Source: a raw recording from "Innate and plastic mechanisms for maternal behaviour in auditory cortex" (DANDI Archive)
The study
Mouse pups away from the nest emit ultrasonic distress calls, and virgin females can learn to retrieve them while co-housed with a mother and litter. The authors imaged calcium in excitatory or inhibitory auditory cortex neurons of female mice during pure tones, pup calls and calls morphed in tempo, to ask how innate mechanisms, experience with pups and oxytocin shape responses to calls.

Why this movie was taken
It is one of many recordings, from a control series in which a pup-naive virgin, never co-housed, heard calls under the microscope on three consecutive days. This is day 2, mouse NV120 (C57BL/6), in vivo. Calls with changed intervals between syllables were played; sound times are not stored. One grey panel shows two-photon fluorescence of a calcium indicator (not named) in excitatory neurons; a cell brightens as calcium rises with firing. The rate is 3.906 frames/s; the clip runs 0 to 58.62 s, an excerpt (raw frames 820-1053 of 1220). A 5-frame running mean (1.3 s) and 1.1 px smoothing blur fast events; flickering grain is photon noise. Contrast is fixed; motion and bleaching are uncorrected. Scale is not recorded; orientation may be rotated or mirrored. The recording was not chosen for its content and may be uneventful.

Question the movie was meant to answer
Do excitatory neurons in a pup-naive female's auditory cortex change their calcium signal while tempo-morphed pup calls are played, and if so which cells and when?

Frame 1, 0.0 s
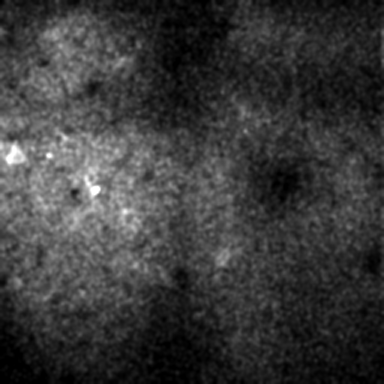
Excitatory neurons of the auditory cortex sit here in a dense felt of their own dendrites and axons, the neuropil, and the calcium indicator fills both. When such a cell fires, voltage-gated channels admit calcium and the indicator brightens within a fraction of a second, then fades over roughly a second as pumps and buffers clear the calcium. In other work, these neurons receive sound-driven thalamic and recurrent cortical input held in check by local inhibition, so responses to sound are sparse: in awake rats a sound drove under 5% of cells strongly at any instant (PMC2214813). Here a pup-naive virgin hears calls with altered syllable intervals, testing whether her cells respond to tempo without maternal experience.

At this moment most of the tissue shows only diffuse neuropil signal, with few distinct somata. A triangular cell at the tissue's edge of view, its centre slightly dimmer as if the nucleus holds less indicator, looks pyramidal. A compact bright body with a short process lies beside a small dark gap, probably an unlabelled cell or a capillary; a faint patch farther off is too close to photon noise to call a cell. Broad dark zones are probably shadows of overlying vessels, so dimness there does not mean silence. One frame cannot separate firing from high resting calcium, heavy expression or an unhealthy, indicator-filled cell; only changes over time can.

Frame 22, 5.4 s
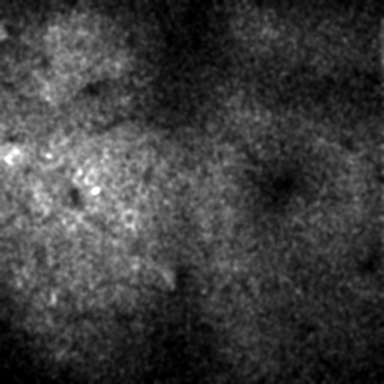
Two excitatory structures probably admit calcium early in this interval. An elongated cell or thick dendrite in the upper patch of neuropil, and an oblique process bordering the dark zone at the lower edge of the main patch, both rise past half height by 0.8 s and peak near 1.5 s, at about 50% and 80% above baseline. The process falls to half by about 3 s and the elongated structure by about 4.4 s, longer than a single brief burst would need, so firing probably continued. Both stay in place while they fade, and the surrounding fine structure does not change, so calcium entry and clearance explains them better than movement.

The compact bright body varies, dimming around 2.6-3.6 s and recovering by 4.6 s, but by no more than photon noise allows. The triangular cell stays bright throughout, which favours high resting signal over a brief response. What looked like a short process beside the compact body is more like the rim of a neighbouring soma with a dim nucleus. By 5 s the neuropil begins to brighten across the field, and a small body low in the main patch rises with it. Without sound times, none of this can be tied to a call.

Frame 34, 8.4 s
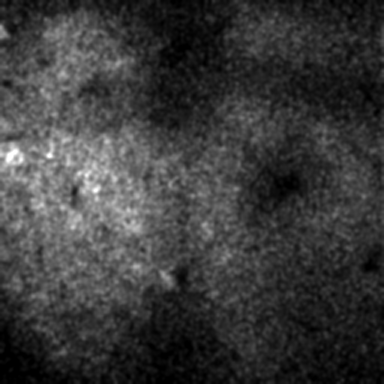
A broad rise in activity probably occupies this interval: the neuropil is about 8-10% brighter in the main patch from 5 to 8 s, and more than 10% brighter across the shadowed far field, before settling by 9 s. Neuropil signal pools many dendrites and axons, so shared input to the local network would look like this, although a passing change in blood flow or light path could contribute.

Several excitatory structures brighten within the same seconds. A cell cut off by the edge of view beside the upper patch climbs from 5.1 s to roughly double its baseline and is still high at 8 s. The oblique process at the lower edge of the main patch has a second transient near 6.4 s, about 80% above baseline, with a weaker rise in the elongated structure above. A small body low in the main patch peaks at 5.6 s, and another beyond the upper patch near 7.4 s.

The ring-shaped somata and the unlabelled gap change outline from frame to frame only as much as photon noise would produce, so their opening and narrowing are not signs of movement or of calcium. The triangular cell stays bright.

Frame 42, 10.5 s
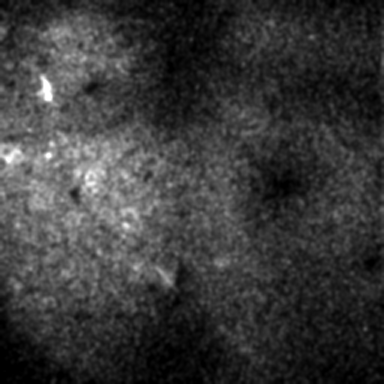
The elongated cell or thick dendrite in the upper patch probably fires again, more strongly than at 1.5 s. It is faint at 9.5 s, reaches half height by 9.7 s and is among the brightest objects by 10.2-10.5 s, with a taper and small side projection that suggest a dendrite leaving a soma. The running mean would stretch a sudden onset over about a second, so the true rise may be faster.

The oblique process at the lower edge of the main patch brightens together with it, passing half height at the same time. The two also rose together near 1.5 and 6.4 s, which suggests shared input, or perhaps two parts of one cell. The cell cut off at the edge of view meanwhile falls to half of its earlier rise by 9 s, as calcium is cleared.

The brain slides sideways by less than a tenth of a cell width around 9 s and is back by 10 s, too little to create these changes. The ring-shaped somata and the unlabelled gap keep their form within photon noise, so nothing else points to a new depth.

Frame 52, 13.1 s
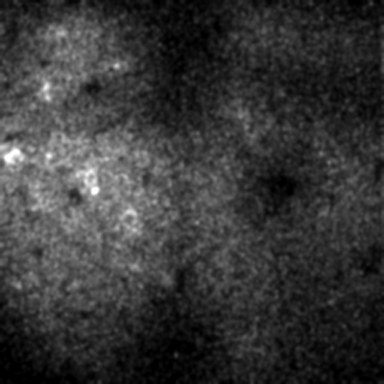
Calcium is probably being cleared from the two structures that fired. The elongated cell or dendrite in the upper patch peaks around 11.0-11.3 s, about 85% above its baseline, and falls to half by 12.8 s; the oblique process at the lower edge of the main patch peaks around 11.0-11.5 s and halves by 12.5 s. As the elongated structure fades, only its thickest parts stand out as two faint spots, as expected when a shape sinks into photon noise.

The surrounding tissue keeps the same fine structure, so this is one of the clearest calcium transients so far: it rises within about a second, fades in place over one to two seconds, and leaves neighbouring cells unchanged. Whether it is a soma or a thick dendrite stays open, so the firing may belong to a cell body outside the plane.

The compact body below the ring-shaped soma goes from weak at 11.0 s to clearer at 12.5 s, but by about 20% either side of its usual level, near the limit of noise. The second dim-centred soma shows a clearer rim without a sustained rise, consistent with a quiet cell. The triangular cell stays bright.

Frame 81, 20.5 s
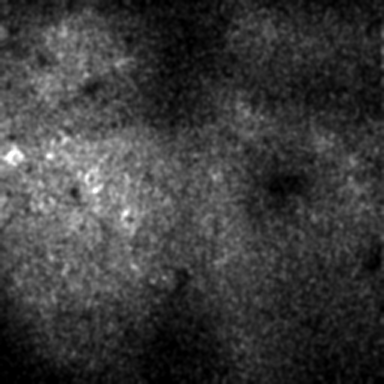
One excitatory cell gives a strong calcium transient here. The cell cut off by the edge of view beside the upper patch starts to rise near 13.8 s, peaks at 15.6 s at about three and a half times its baseline, halves by 17.4 s and is nearly back by 20 s. It was active at 5-9 s too. A fast rise and a slower fade in place are what a burst followed by clearance produces, and the tissue shifts too little to bring a cell of that width into view.

A small body near the distant dark zone is active at almost the same time: it rises from 13.3 s, peaks at 14.6 s at about 2.7 times baseline and is gone by about 16.5 s, so it is probably a process or small cell with a brief calcium entry. The neuropil brightens by only about 5% near 14.5 s, so these two stand out from a mostly quiet network.

The second dim-centred soma shows no cell-wide rise; a point touching its rim brightens by about 40% at 16.9 s and fades within about a second, probably in a neighbouring process. Changes in the completeness of its rim, and in the compact body, stay within photon noise. The triangular cell and the spot beside it stay bright.

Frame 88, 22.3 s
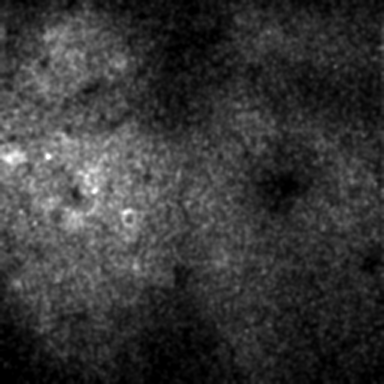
A diffuse patch below the unlabelled gap brightens, probably an excitatory cell or dendrite just out of focus taking up calcium. It passes half height at 20.7 s, reaches about 30% above baseline by 22.3 s and has not yet faded. Because the rest of the tissue keeps its fine structure, local calcium entry is a better explanation than a new optical section.

The neuropil in the far field is about 10% brighter near 20.5 s and settles by 22 s, with a smaller rise in the main patch. A weak shared input could do this, though so could a passing change in blood volume overhead.

The triangular cell, the ring-shaped soma beside the gap and the gap itself look different from one frame to the next, but only by as much as photon noise makes them vary throughout. The second dim-centred soma has an even, closed rim at 21.8-22.3 s without brightening overall, so it is probably quiet.

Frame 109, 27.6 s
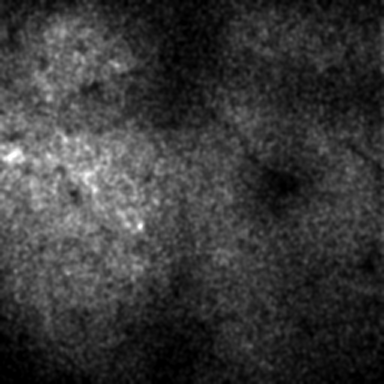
The best candidate so far for a calcium transient in a ring-shaped soma appears here. The small soma near the triangular cell rises from about 23.0 s to a third above its baseline at 24.1 s, and most of that rise is gone by 25.1 s. The rim and the centre brighten together and in place, as a brief burst followed by clearance would make them. The rise is about five times the noise of nearby neuropil, but it is brief and single, so it stays a candidate rather than a certainty.

A punctum touching the second dim-centred soma is clearer: it passes half height by 26.1 s, peaks near 27.1 s at about 75% above baseline and is still bright at 27.6 s. The soma itself does not brighten, so calcium probably enters a neighbouring dendrite or axon; the same point rose briefly at 16.9 s. The diffuse patch below the gap halves by 23.6 s and returns to baseline, completing a slow transient of about three seconds.

Broken or closed rims, the triangular cell's dim centre and the visibility of a thin unlabelled line, probably a capillary, vary within photon noise, and the tissue as a whole keeps the same structure.

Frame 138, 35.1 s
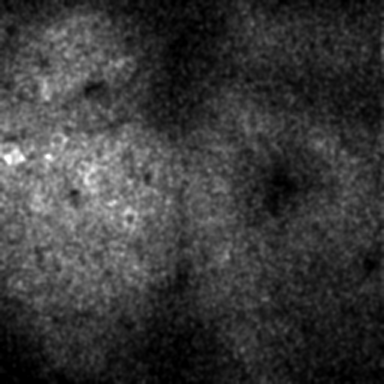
The elongated cell or dendrite in the upper patch probably fires once more, and the rest of the network stays near rest. It looks two-lobed this time, but lies exactly where the structure that brightened at 1.5 and 11 s lies. It passes half height at 27.9 s, peaks at 28.7 s at about 50% above baseline, halves by 29.4 s and is mostly gone by 30.2 s, so calcium entry was smaller and shorter than at 11 s. The oblique process at the lower edge of the main patch does not rise with it this time, so the two are not always coupled.

The punctum beside the second dim-centred soma halves by 28.9 s and disappears, as calcium is cleared from that process. The second soma's rim, the small soma near the triangular cell and the unlabelled gap vary only within photon noise through the whole interval; the small soma's apparent loss and return of its rim therefore says nothing about firing or movement. The triangular cell and the spot beside it stay bright, consistent with high resting signal.

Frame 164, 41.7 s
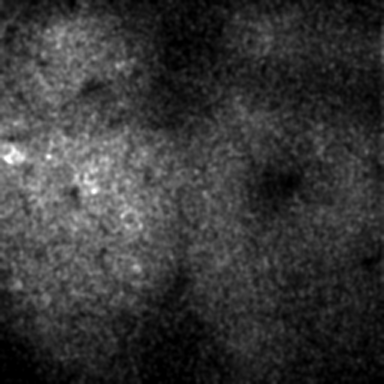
The elongated cell or dendrite in the upper patch, active at 1.5, 11 and 28.7 s, probably admits calcium again. It is faint at 35.1 s, peaks at 36.1 s at about 40% above baseline, halves by 36.6 s and is nearly gone by 37.4 s. It fades in place and the tissue around it keeps the same fine structure, so a brief burst and clearance is the best explanation. Its repeated small transients, separated by many seconds, mark it as one of the few structures in view with recurring activity.

The small body beyond the upper patch that was active near 7.4 s also brightens, peaking near 41.0 s about 60% above baseline. The oblique process at the lower edge of the main patch has sunk to its dimmest level of the clip so far and stays quiet.

The compact body, the second dim-centred soma and the small soma near the triangular cell vary by about 10%, no more than photon noise, so their apparent fading and return need no drift. The neuropil shows no sustained rise, so nothing here suggests a broad network response to calls.

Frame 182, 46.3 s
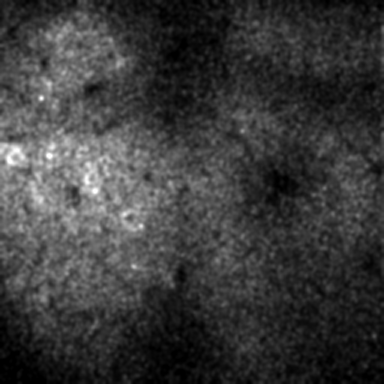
Several small processes admit calcium in turn, while no excitatory soma shows a transient. The point on the side of the second dim-centred soma rises first, peaking at 42.8 s about 50% above baseline. A punctum beyond that soma, probably a dendrite or axon in cross-section, follows: it is absent at 42.5 s, peaks at 43.5 s about 80% above baseline and halves by 44.3 s. Both rise and fade in place and the tissue keeps its fine structure, so local calcium entry is the simplest reading.

The oblique process at the lower edge of the main patch, dim for more than twenty seconds, recovers and peaks at 45.6 s. A new punctum in the upper patch appears from 45.6 s and is bright at 46.1 s, at the foot of the elongated structure, which itself stays faint.

The compact body dips by about a quarter at 44.5-44.8 s and returns by 46.3 s, its largest change in the clip so far, but barely beyond noise and without a clear cause. The second soma's rim, the triangular cell's dim centre and small unlabelled spots vary within photon noise, and the spot beside the triangular cell does not rise measurably.

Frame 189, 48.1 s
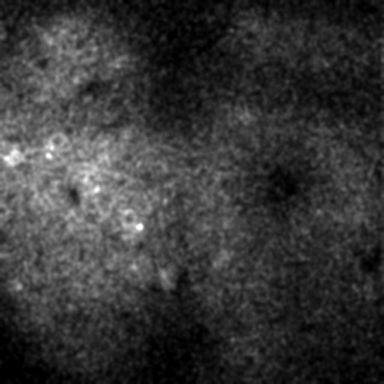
The neuropil gives its largest brief rise so far, about 12% in the main patch at 47.1 s, starting near 46.1 s and over by 48 s. Shared input to many dendrites and axons could produce it. However, this is also the moment when the tissue's fine structure departs most from its usual form, so a small, short movement of the brain probably contributes. The rise is uneven, with only about 4% just beyond the patch, so it is not a simple change in illumination.

Several puncta, probably processes, brighten within the same seconds. The one touching the second dim-centred soma passes half height at 46.3 s and reaches about 75% above baseline at 48.1 s, with an oblique tail at 47.4-47.6 s that looks like its dendrite. One across the gap peaks at 46.9 s and halves by 47.9 s, another beside the persistent spot peaks at 47.4 s, and one lies in the upper patch. Their rise together fits shared input, but movement could also add to it.

The second soma's rim does not brighten. The small soma near the triangular cell shows a closed ring from 47.6 s without a measurable rise. Changes in the unlabelled gap stay within photon noise.

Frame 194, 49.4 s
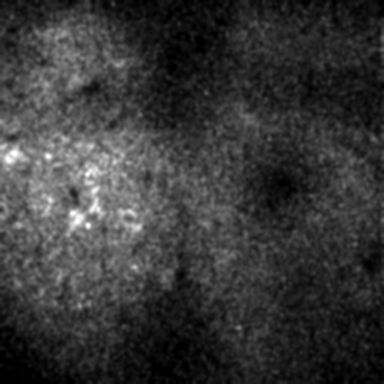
A branched excitatory structure below the unlabelled gap lights up quickly, probably as calcium enters a dendrite or a small cell body with its dendrites. It passes half height at 48.6 s and reaches about 50% above baseline by 49.4 s; a forked process above it and a punctum beside it rise together with it, all round a dim centre that may be another soma's nucleus. The body lies where the diffuse patch brightened at 21-23 s, so the same cell or dendrite was probably active then, more weakly.

The tissue has regained its usual fine structure, and neighbouring cells do not brighten with it: the ring-shaped soma beside the gap and the compact body that touches it stay at their usual level. A new depth would change them as well, so local calcium entry is the better reading. Because fork, body and punctum rise within about the same second, an action potential spreading back into dendrites, or a dendritic spike, is more likely than input to a single synapse; in other work, calcium in a shaft and its spines together points that way (PMC6664352).

The oblique process at the lower edge of the main patch also peaks at 48.4 s, about 60% above baseline, and the punctum touching the second soma begins to fade.

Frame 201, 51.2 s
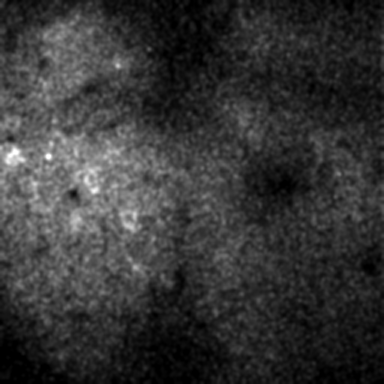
Calcium is probably being cleared from the branched structure below the unlabelled gap. Body and forked process form a nearly continuous line at 49.7-49.9 s, as a single branching dendrite would; the fork then halves by 50.2 s and the body by 50.7 s, softening into a diffuse patch as it dims. The decay of about a second from the peak, partly set by the running mean, is as expected after a burst. The thin branches disappear first because they hold least indicator, so a change of focus is not needed, and the surrounding tissue keeps its fine structure.

The remaining patch looks like the one at 22 s, which supports the view that the same cell or dendrite was active then.

The punctum touching the second dim-centred soma has faded, completing a transient that began near 46 s. The second soma is about 15% brighter at 50.9 s, its highest so far, but this is less than three times its usual fluctuation. The shape of the gap, the dark spots and a punctum in the distant neuropil change only within photon noise. The triangular cell and its neighbouring spot stay bright.

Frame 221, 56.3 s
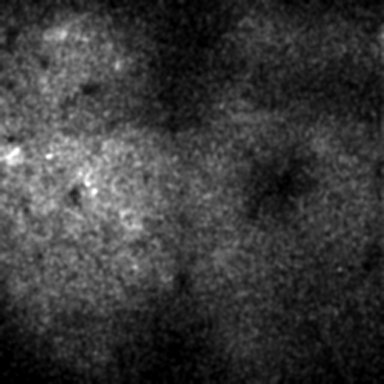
The network is mostly quiet, with one small process and one larger body active. A punctum touching the ring-shaped soma beside the gap passes half height at 53.0 s, peaks near 54.0 s at about 40% above baseline and halves by 55.6 s. The ring itself does not brighten all round, so calcium probably enters a process lying against the soma rather than the soma itself. The tissue keeps the same fine structure through the event, so local calcium entry is a better reading than a change of depth.

An elongated body in the upper patch begins to brighten, passing half height by about 56.1 s.

The second dim-centred soma looks lost at 53.8 s and closed again by 55.5 s, but its total signal changes by less than 10%, as photon noise alone produces for so faint a ring. The unlabelled gap pales and sharpens within the same limits. The neuropil stays level, and the triangular cell stays bright, as before.

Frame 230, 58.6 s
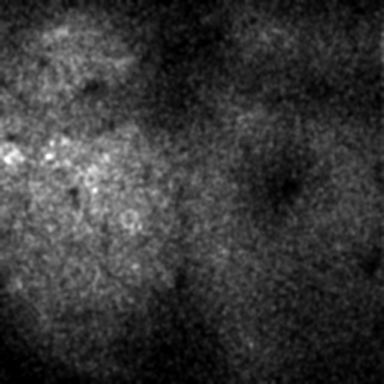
The elongated body in the upper patch finishes a short calcium transient, and the clip ends with the rest of the network near rest. The body peaks around 57 s at about 45% above baseline and halves by 57.9 s, fading in place as pumps and buffers would clear calcium, though some signal remains at the end.

The second dim-centred soma closes its rim at 56.8-57.1 s, but its total signal does not rise, so this is not a calcium transient. Its rim, the ring-shaped soma beside the gap and the gap itself vary within photon noise, as they have throughout. Several points emerge around the persistent spot beside the triangular cell in the last second, too late to judge.

Across the clip, activity was sparse and local: the cell cut off at the edge of view, the elongated cell or dendrite, the branched structure below the gap and a few puncta gave transients in place, while most ring-shaped somata stayed quiet. The neuropil rose briefly at 5-8 s and 47 s. Without sound times, none of this can be assigned to calls, and tempo sensitivity stays untested.

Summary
Excitatory cortical neurons admit calcium when they fire, and the indicator brightens until pumps and buffers clear it. Activity here was sparse and local. A cell cut off by the edge of view rose at 5-9 s and, to about three and a half times baseline, at 15.6 s. An elongated cell or thick dendrite in the upper patch brightened at 1.5, 6.4 (weakly), 11.0, 28.7 and 36.1 s, and a small body near the distant dark zone at 14.6 s. A branched structure below the unlabelled gap rose weakly at 22 s and clearly at 49.4 s, and several puncta rose for one to three seconds. The triangular cell, probably pyramidal, and the spot beside it stayed bright, consistent with high resting calcium or heavy expression.

The tissue mostly stayed in one plane: its fine structure matched equally well 5 s and 51 s apart, apart from a probable brief movement near 47 s. Rims that seem to open and close, and a gap that seems to change shape, are what photon noise alone produces.

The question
Partly answered. Some excitatory structures do change their calcium signal while calls are played, at the times above. The second dim-centred soma and the ring-shaped soma beside the gap show no clear transient; a rise of about 20% or more, lasting a second, should have been seen. The small soma near the triangular cell rose by a third at 24.1 s, a single brief candidate. The neuropil rose by 8-10% at 5-8 s and by 12% at 47.1 s, the second with probable movement. Sound times are missing, so neither call responses nor tempo sensitivity can be assigned. Weaker responses could be hidden by noise and averaging; this is not evidence of unresponsiveness.

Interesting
1. The elongated structure and the oblique process at the lower edge of the main patch rose together near 1.5, 6.4 and 11 s, but not later: the first rose alone at 28.7 and 36.1 s, the second alone at 45.6 and 48.4 s. Shared input that waxes and wanes would do this; three coincidences are few. Longer recordings with sound times would test whether calls drive the pairing.

2. The branched structure, fork and punctum lit together at 49 s, and single puncta brightened at 27.1, 43.5 and 48.1 s without a rise in a visible soma. These may be dendritic or axonal signals. In other work, dendritic calcium can reflect back-propagating spikes, local spikes or synaptic input (PMC6664352). Imaging soma and dendrite of the same sparsely labelled cell would separate them.

3. The triangular cell never changed by more than noise. Persistence is certain; the cause is not. In other work, neurons with indicator-filled nuclei respond less (PMC9699699). Here the nucleus is about as bright as its rim on average, which fits filling or the optical section's thickness. A depth stack, a calcium-independent marker and re-imaging across days would decide.

